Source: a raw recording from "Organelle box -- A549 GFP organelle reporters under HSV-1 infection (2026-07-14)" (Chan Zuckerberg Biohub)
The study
Live A549 human lung adenocarcinoma cells, each well carrying one GFP-tagged organelle marker, are left uninfected or given mCherry-tagged herpes simplex virus 1 (HSV-1) at MOI 3 and imaged on a spinning-disk confocal every 3 h. For this marker there are 32 infected-well fields (C1, D1) and 16 uninfected control fields (A1, B1).

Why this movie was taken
It is one field of a systematic collection, not chosen for what it shows, and may be uneventful. This well received virus. Four panels of the same field: top left, GFP-tagged NCLN (endoplasmic reticulum marker), a maximum projection that may not span the cells' whole depth; top right, label-free phase, one plane; bottom left, the virus's mCherry, which reports infected cells, one plane; bottom right, Hoechst (DNA), one plane. Seven frames at 0, 3, 6, 9, 12, 15 and 18 h after virus addition; 0.351 µm per pixel. Contrast is fixed, fluorescence has gamma 0.7 and the brightest parts can saturate. There is no correction for bleaching, drift or focus. Cells can move, divide or detach unseen between frames.

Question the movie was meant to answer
Do the ER marker, cell shape, viral mCherry signal and nuclear DNA stain change over 18 h after virus addition, and if so when and in which cells?

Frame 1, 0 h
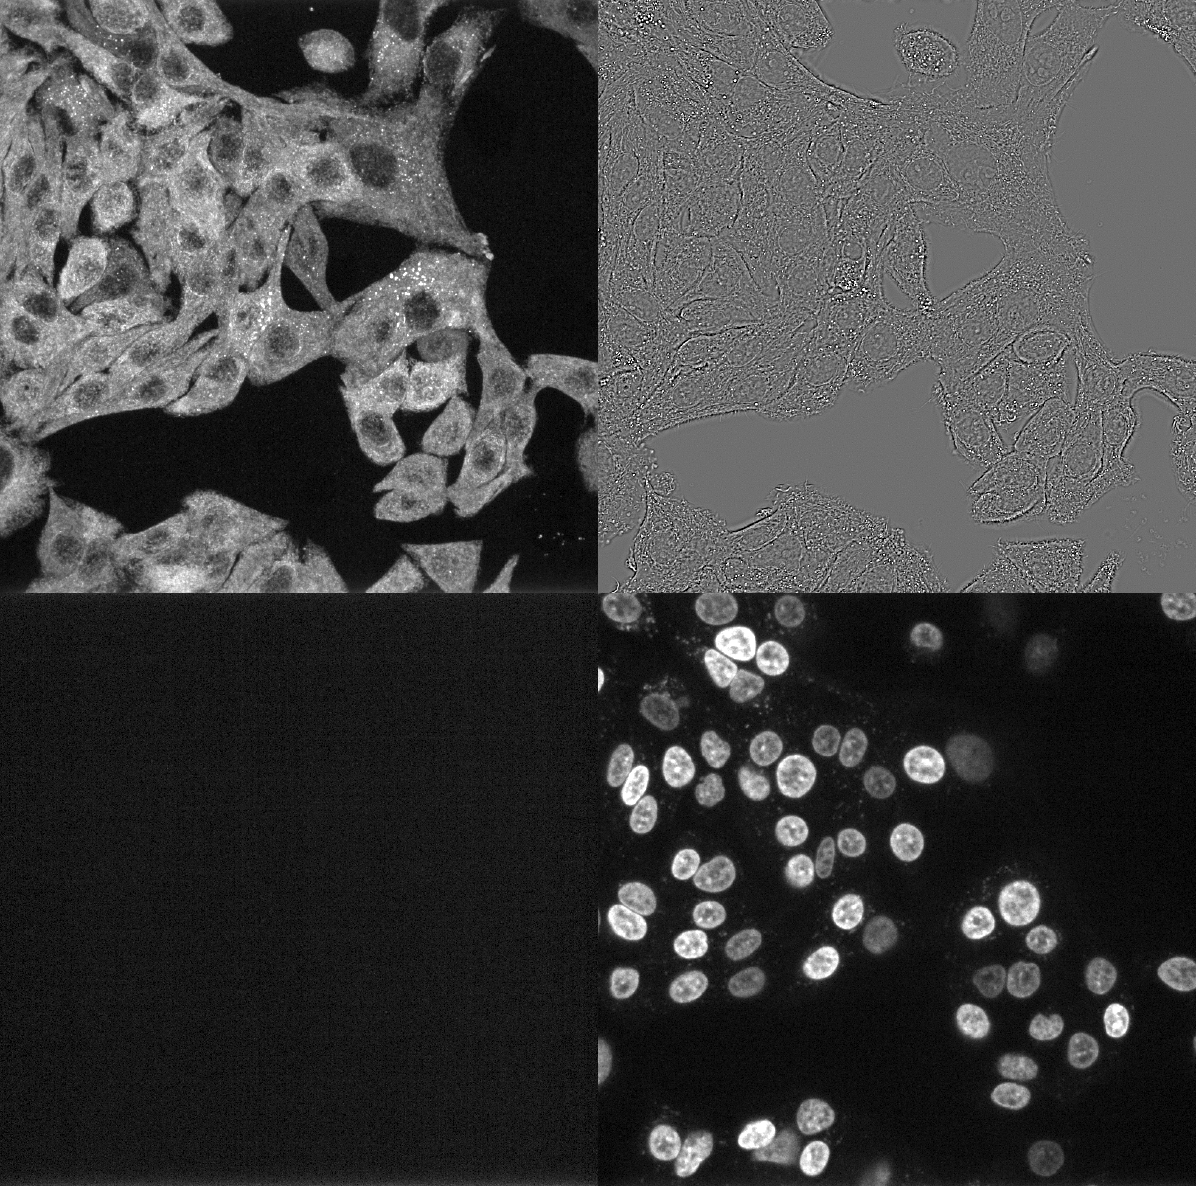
These A549 cells, epithelial in origin, are about to show how the endoplasmic reticulum and nucleus respond as HSV-1 takes over. NCLN (nicalin) sits in the ER membrane, where, from other work, it joins a translocon complex that helps multi-spanning membrane proteins fold and insert. HSV-1 depends on both compartments: it transcribes and copies its DNA in the nucleus, makes its glycoproteins at the ER, and sends capsids out through the nuclear envelope, whose outer membrane is continuous with the ER.

At virus addition the cells look healthy. They spread in cohesive islands with cell-free gaps, and one large, flat cell stretches along a gap edge. NCLN fills the cytoplasm, spares the nuclei and brightens around some of them, as expected for ER. Scattered bright puncta in some cells could be NCLN aggregates or autofluorescent lysosomes; they precede any viral expression, so they are not an infection effect. The nuclei are smooth ovals with textured chromatin and dark, probably nucleolar, gaps. Their Hoechst brightness varies, probably through dye uptake, DNA content and the single focal plane.

No cell shows viral mCherry above background. That fits a reporter not yet made, and does not reveal which cells virus has reached.

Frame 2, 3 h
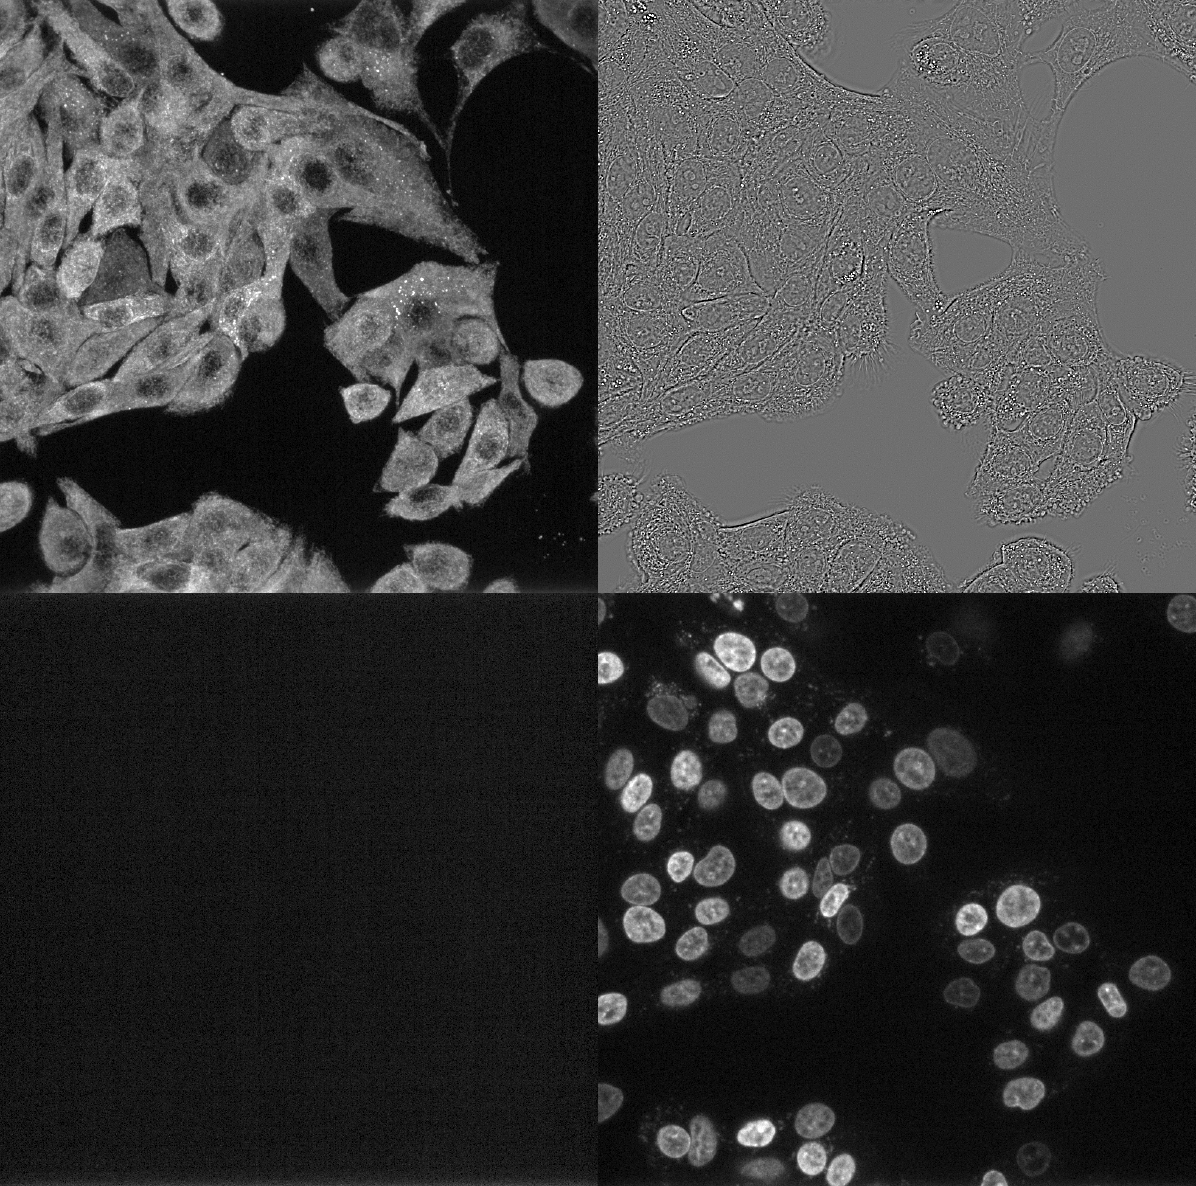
The cells are still in the phase before reporter expression: no cell shows viral mCherry above background. At MOI 3 many have probably been entered by now, and in other work HSV-1 immediate-early genes are already active by 3 h, so a dark reporter does not mean no infection; mCherry must also be made and mature.

The cells stay motile and adherent. The large flat cell draws its margin in and tapers along the gap, a neighbour pulls away trailing a thin process, and a stretched cell beside the lower cluster becomes compact. Fine spikes at one island edge are probably retraction fibres. Ordinary migration could explain each of these, but the area the cells cover slips slightly (66 to 63% of the field) while uninfected wells spread over the same interval, so a first hint of viral retraction is possible.

NCLN still fills the cytoplasm, with no clear ER reorganization. Many nuclei are dimmer in Hoechst; most uninfected wells dim too, so bleaching or dye loss explains much of this. Two faint nuclei, in a cell above the main island and one at the field's lower margin, differ: their stain lies in a thin rim around a darker centre, a pattern absent from uninfected nuclei at this time. Early viral chromatin displacement is possible there, though a shifted focal plane is not excluded.

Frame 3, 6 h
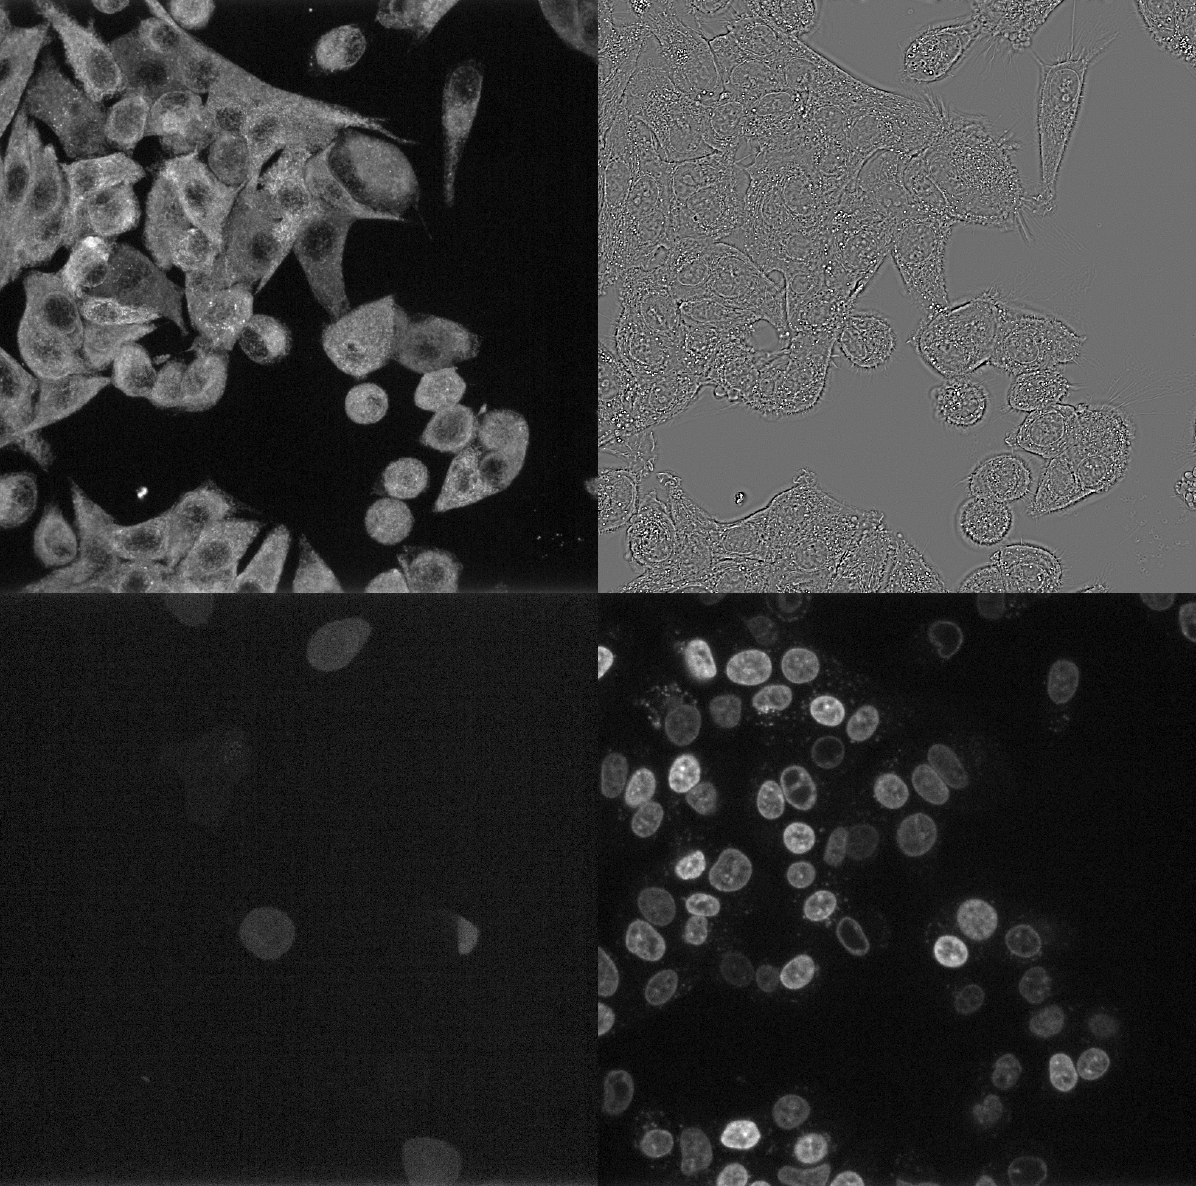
Viral gene expression is now detectable: mCherry appears in about five cells, with one much fainter patch inside the main island. The reporter fills nucleus and cytoplasm evenly in the clearest cells, but in the faint patch it already forms small spots inside a nucleus reduced to a Hoechst rim. The staggered onset probably reflects differences in viral dose and cell state, so dark cells may still be infected; in Vero cells, onset of an HSV-1 mCherry reporter also varies by more than 3 h (PMC5671993).

Several mCherry-positive cells, including two rounded ones, have nuclei with Hoechst confined to a thin rim. From other work, HSV-1 replication compartments expand and push host chromatin against the envelope (PMC6832731). The two clearest rims of 3 h lie in cells that are now positive, which strengthens their viral reading; bleaching alone would not hollow out individual nuclei, and uninfected wells show no such nuclei at 6 h.

Many cells retract and round, and cell cover drops from 63 to 51% of the field: the large flat cell contracts and the lower cluster breaks into compact cells. Most rounded cells lack mCherry, but uninfected wells keep spreading over the same hours, so early viral loss of adhesion is the likely cause, though not proven cell by cell. NCLN stays cytoplasmic; it gathers to one side of the nucleus in one rounded, mCherry-positive cell, which could reflect ER repacking as the cell rounds.

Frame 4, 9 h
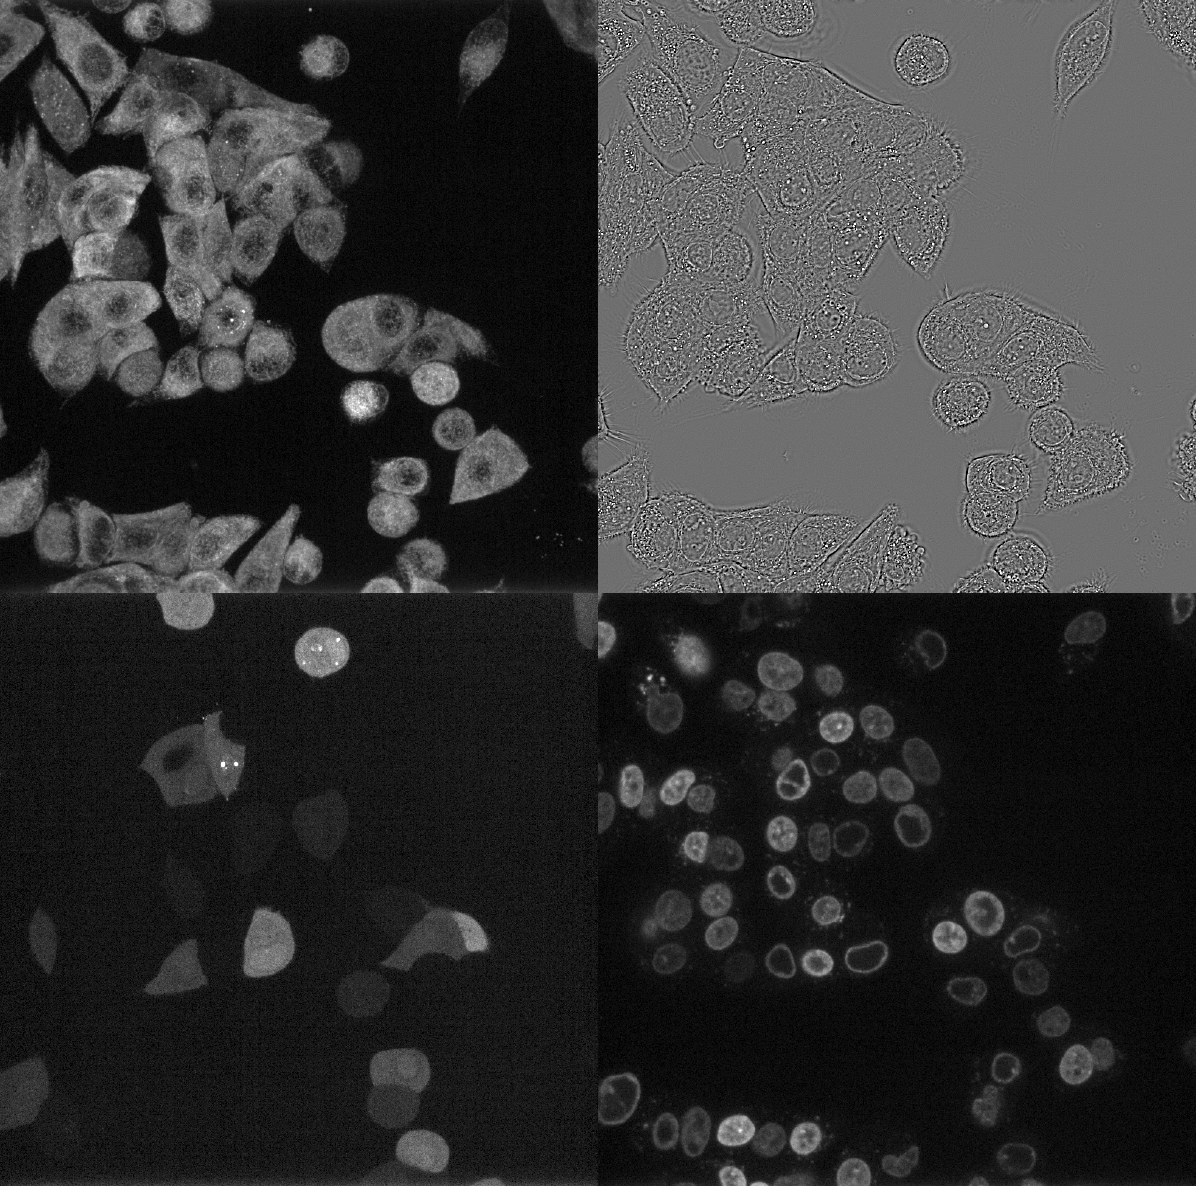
Infection is now widespread and advancing within cells: mCherry-positive cells rise from about five to about twenty, and those positive at 6 h are brighter. The added positives are probably slower cells from the initial inoculum; spread from neighbours is unlikely to have produced reporter this soon.

Chromatin displacement tracks the reporter. Nearly all clearly hollow, rim-like Hoechst nuclei sit in mCherry-positive cells, while dark neighbours keep textured chromatin and uninfected wells show at most one such nucleus per field, supporting expanding replication compartments. The cell that had faint nuclear spots at 6 h is now bright, with larger spots still inside its hollow nucleus, so they could be viral assembly sites or reporter aggregates. The dark patch inside another positive island cell is not its nucleus: its hollow nucleus lies beside the patch and contains reporter. A second, textured nucleus lies partly in the patch, so a reporter-dark neighbour probably overlaps there.

Three compact cells in the lower cluster that rounded before showing mCherry are now positive, so rounding can precede detectable reporter and is more plausibly viral. An elongated positive cell has also rounded, and the main island splits, though some positive cells stay angular.

NCLN stays cytoplasmic, concentrating in one rounded positive cell. The one-sided ER seen at 6 h has evened out, so it was not lasting reorganization.

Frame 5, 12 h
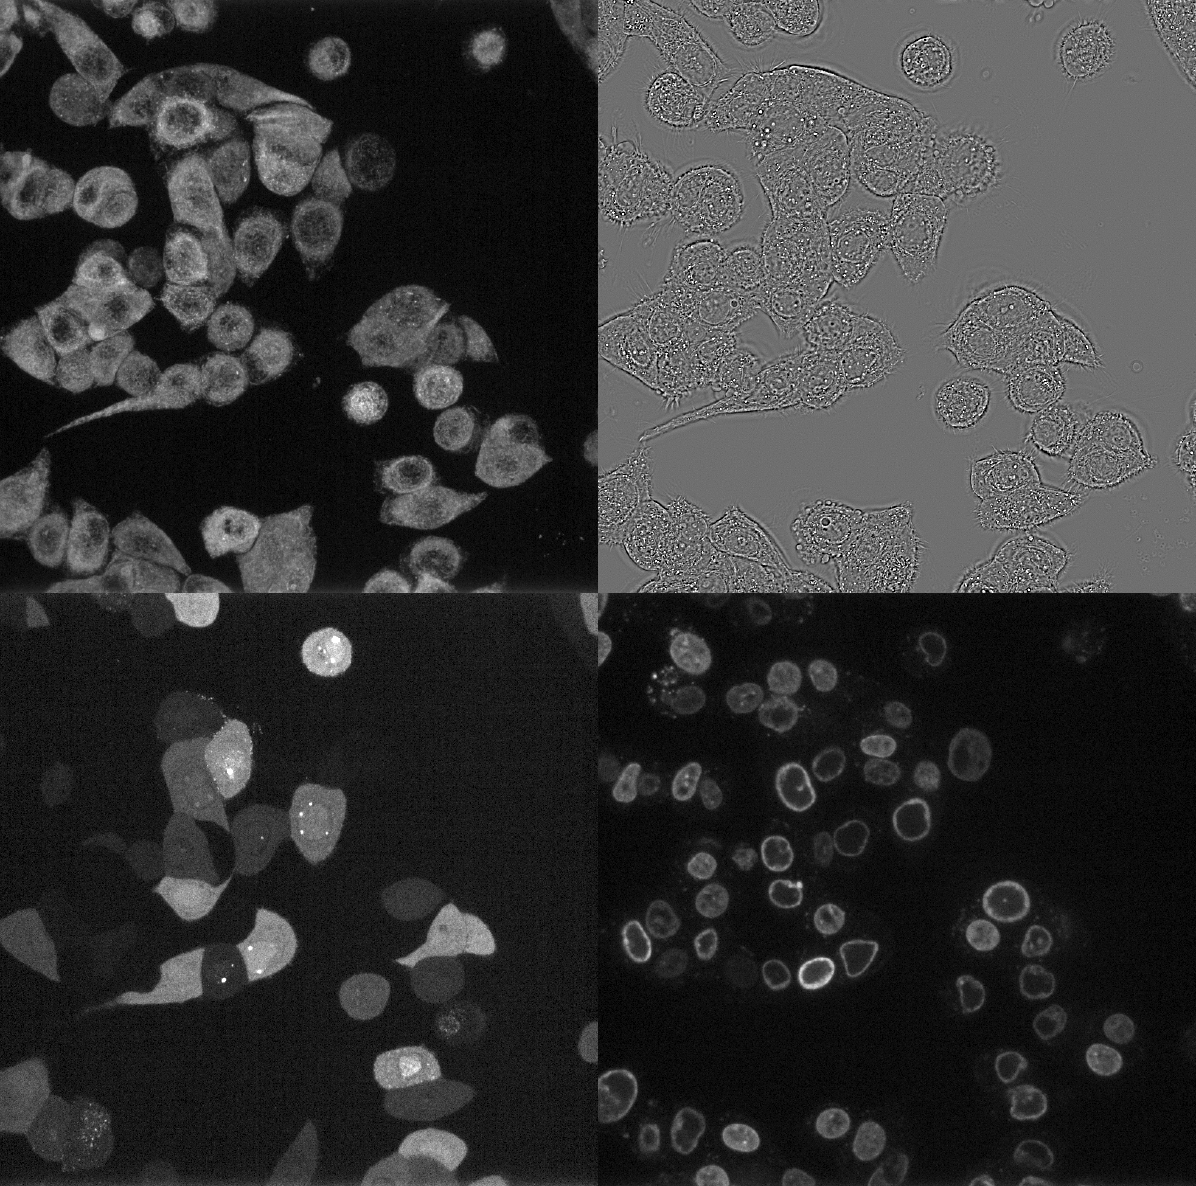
Most cells in the field now express viral genes: about 30 or more are mCherry-positive, and many of the earlier ones are brighter. One cell in the lower cluster concentrates reporter in a nucleus hollow in Hoechst, consistent with viral protein accumulating where host chromatin was cleared. Bright puncta in more cells could be assembly sites or reporter aggregates.

Chromatin displacement advances within single nuclei. A large nucleus in the small separate island was evenly textured at 6 h and partly emptied at 9 h, when its cell was barely positive; the remaining central mass has now gone, leaving a rim and one small spot, while its reporter-dark neighbour stays textured. This favours infection over dye loss.

Shape change is not one-way. One rounded positive cell has re-spread and another draws out a long tail, so infected cells keep adhesion and contractility. The isolated spindle cell rounds without reporter; early infection or mitosis could explain it.

NCLN forms brighter perinuclear rings in a few cells, probably ER compaction; the brightest surrounds the nucleus of a main-island cell whose reporter is still dim. There is no field-wide reorganization.

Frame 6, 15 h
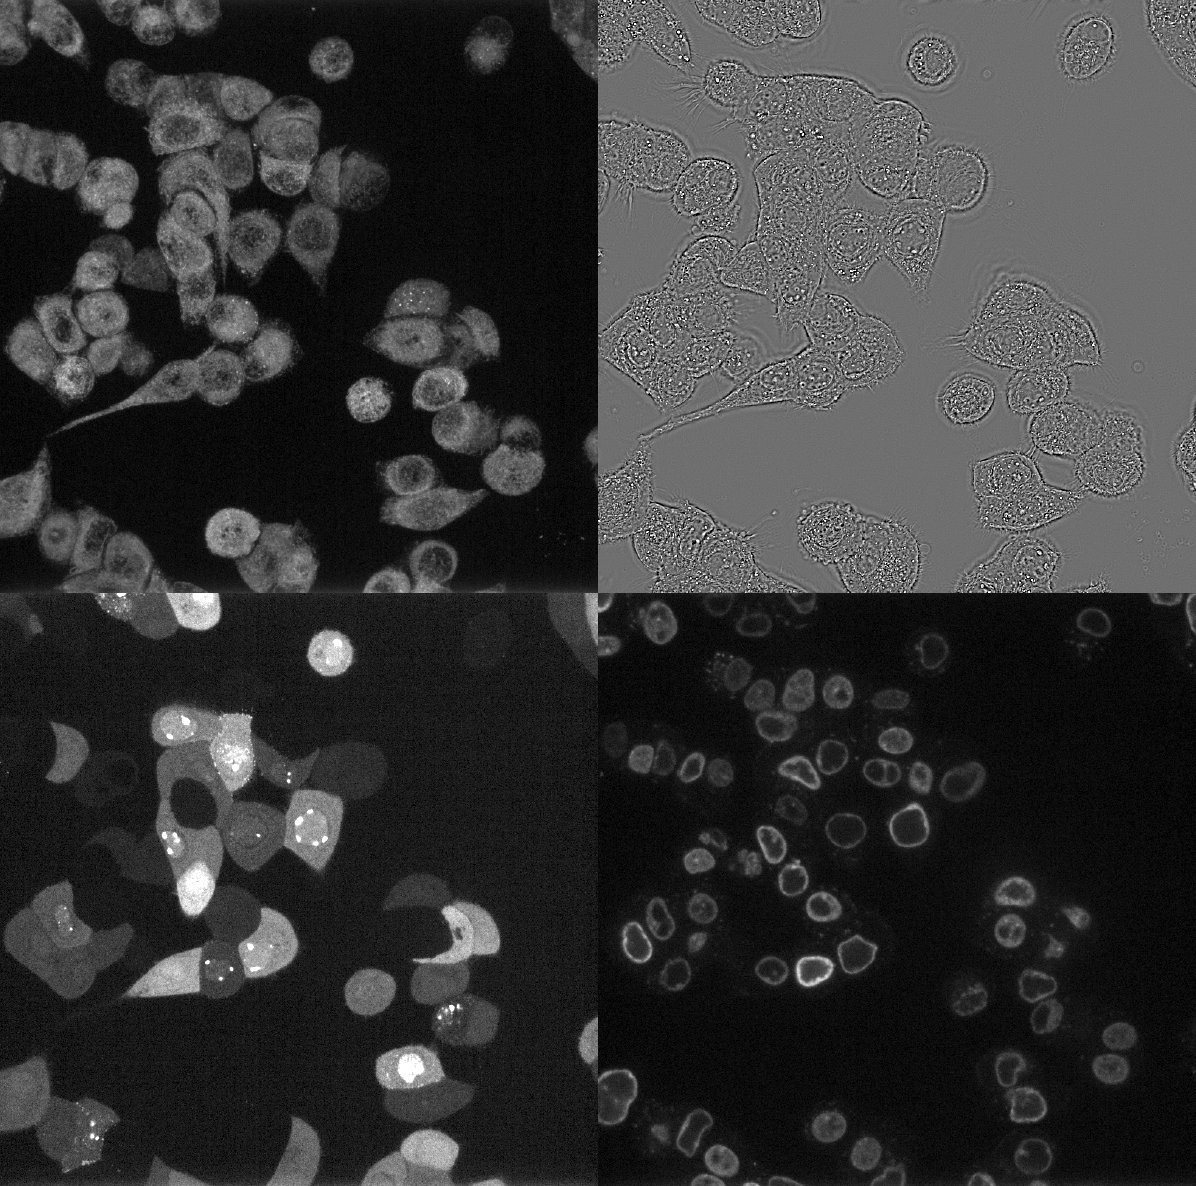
Infection moves from spreading through the field to a late-looking phase inside individual cells. More of the cells that split off beside the main island turn positive, and a dim main-island cell brightens sharply. Nuclear reporter bodies enlarge: one angular cell's few small spots become a ring of larger ones just inside its thin chromatin rim. If mCherry is fused to a structural protein, these could be assembly sites; aggregates remain possible, since badly placed tags on the capsid protein VP26 make it clump in the nucleus (PMC3432071). The lower-cluster nucleus that concentrated reporter is now packed with it.

Nuclei also break from the rim pattern. In faintly positive, NCLN-poor cytoplasm between two island fragments, Hoechst now lies in two clusters of lobes where a single smooth nucleus lay at 9 h, suggesting nuclear fragmentation or severe lobing. Some nuclei in the small separate island look smaller and irregular, perhaps from squeezing, late damage or a changed focal plane. Reporter-dark cells persist: positive cells curve around one there and one in the main island, showing that infection is uneven.

The main island's broad top cell retracts. The isolated cell that rounded at 12 h now has faint mCherry, favouring infection over mitosis, but another rounds while still dark. NCLN remains cytoplasmic; the brightest perinuclear ring from 12 h weakens and broadens as its cell's reporter rises about sixfold, so that compaction is easing rather than lost.

